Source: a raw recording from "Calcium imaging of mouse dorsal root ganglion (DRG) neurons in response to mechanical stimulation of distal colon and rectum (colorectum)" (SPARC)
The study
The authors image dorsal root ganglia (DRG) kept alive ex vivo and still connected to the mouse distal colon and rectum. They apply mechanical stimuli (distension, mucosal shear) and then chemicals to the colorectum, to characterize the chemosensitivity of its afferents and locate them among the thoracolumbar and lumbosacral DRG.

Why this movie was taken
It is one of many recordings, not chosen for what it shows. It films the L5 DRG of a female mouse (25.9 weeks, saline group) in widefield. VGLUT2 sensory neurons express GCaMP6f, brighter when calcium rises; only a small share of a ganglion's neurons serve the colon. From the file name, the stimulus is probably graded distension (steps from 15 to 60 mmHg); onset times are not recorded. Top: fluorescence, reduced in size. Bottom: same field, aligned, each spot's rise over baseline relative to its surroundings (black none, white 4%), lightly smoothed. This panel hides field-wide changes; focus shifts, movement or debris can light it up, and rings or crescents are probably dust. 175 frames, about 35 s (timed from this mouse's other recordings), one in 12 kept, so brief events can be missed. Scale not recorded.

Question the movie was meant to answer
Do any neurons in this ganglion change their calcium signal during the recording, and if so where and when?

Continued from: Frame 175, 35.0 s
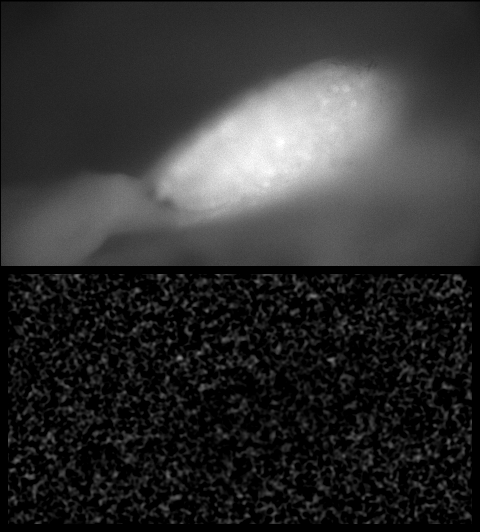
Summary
The L5 ganglion houses pseudounipolar sensory neurons. Stretch of the gut wall can open channels in a colorectal afferent's ending; spikes that reach its soma then admit calcium, which brightens GCaMP6f until pumps and buffers clear it. Few L5 neurons should respond: in earlier work only 7 of 791 colorectal afferents lay in L5, all high-threshold [PMC6513768].

One neuron near the lower margin gave clear transients near 1.6 s (just over 4%) and 3.1 s (about 3%) while the tissue was still, weaker ones at about 5.5 and 6.6 s, and doubtful flickers near 9.5 and 12.5 s. No other soma convincingly joined it.

The ganglion and trunk moved together, by up to half a small soma's width, in four holds of about 5 s: 4.8–9.8, 11.5–16.2, 17.9–22.7 and 24.5–29.4 s, with partial releases between them. A second recording of this mouse shows nearly the same timing, and the published protocol uses 5 s steps of 15, 30, 45 and 60 mmHg [PMC6513768], so these holds probably mark the distension steps. Separately, dimming of 1–2% crossed the ganglion at 26.6–27.2 s and again at 29.8–32.0 s without matching movement; passing out-of-focus shadows fit better than falling calcium.

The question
The movie answers this partly. Yes, one neuron near the lower margin changed its calcium, most clearly at 1.0–3.8 s, when nothing moved. Its changes at 5.2–6.6 s are probable, those later doubtful. It was most active before the first probable step and did not follow later ones, so it was probably not distension-driven. I saw no other convincing response. The cleft patches (18.3–22.7 and 24.5–29.4 s) follow the third and fourth holds, but they lie in a dark gap, scale with displacement and vanish within 0.2 s of release, faster than somatic GCaMP6f usually clears (1–2 s). Brief, deep or movement-masked transients could be missed, and stimulus timing is inferred, not recorded.

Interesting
1. The lower-margin neuron is active early, then falls silent. It was probably discharging spontaneously, with one or a few spikes per transient; recovery from an earlier stimulus is possible. I am fairly confident of the transients, not of the cause. Full-rate traces, longer baselines and a colonic retrograde tracer would separate these.

2. Distension probably pulls the whole preparation through the nerve, creating stimulus-locked signals at tissue edges that can pass for afferent responses. I am confident of the movement and its regular timing; the link to pressure is an inference. Synchronised pressure records, a calcium-insensitive fluorophore and trials with the nerve slackened or the colon left undistended would test it.

3. Small bright somata stand out at the broad end without convincing transients. They could be a clustered neuronal class, cells with more GCaMP6f or higher resting calcium, or simply the cells in focus. I am confident of the brightness, not its meaning. A focal stack, subtype staining and calibration with ionophore and calcium chelator would distinguish these.

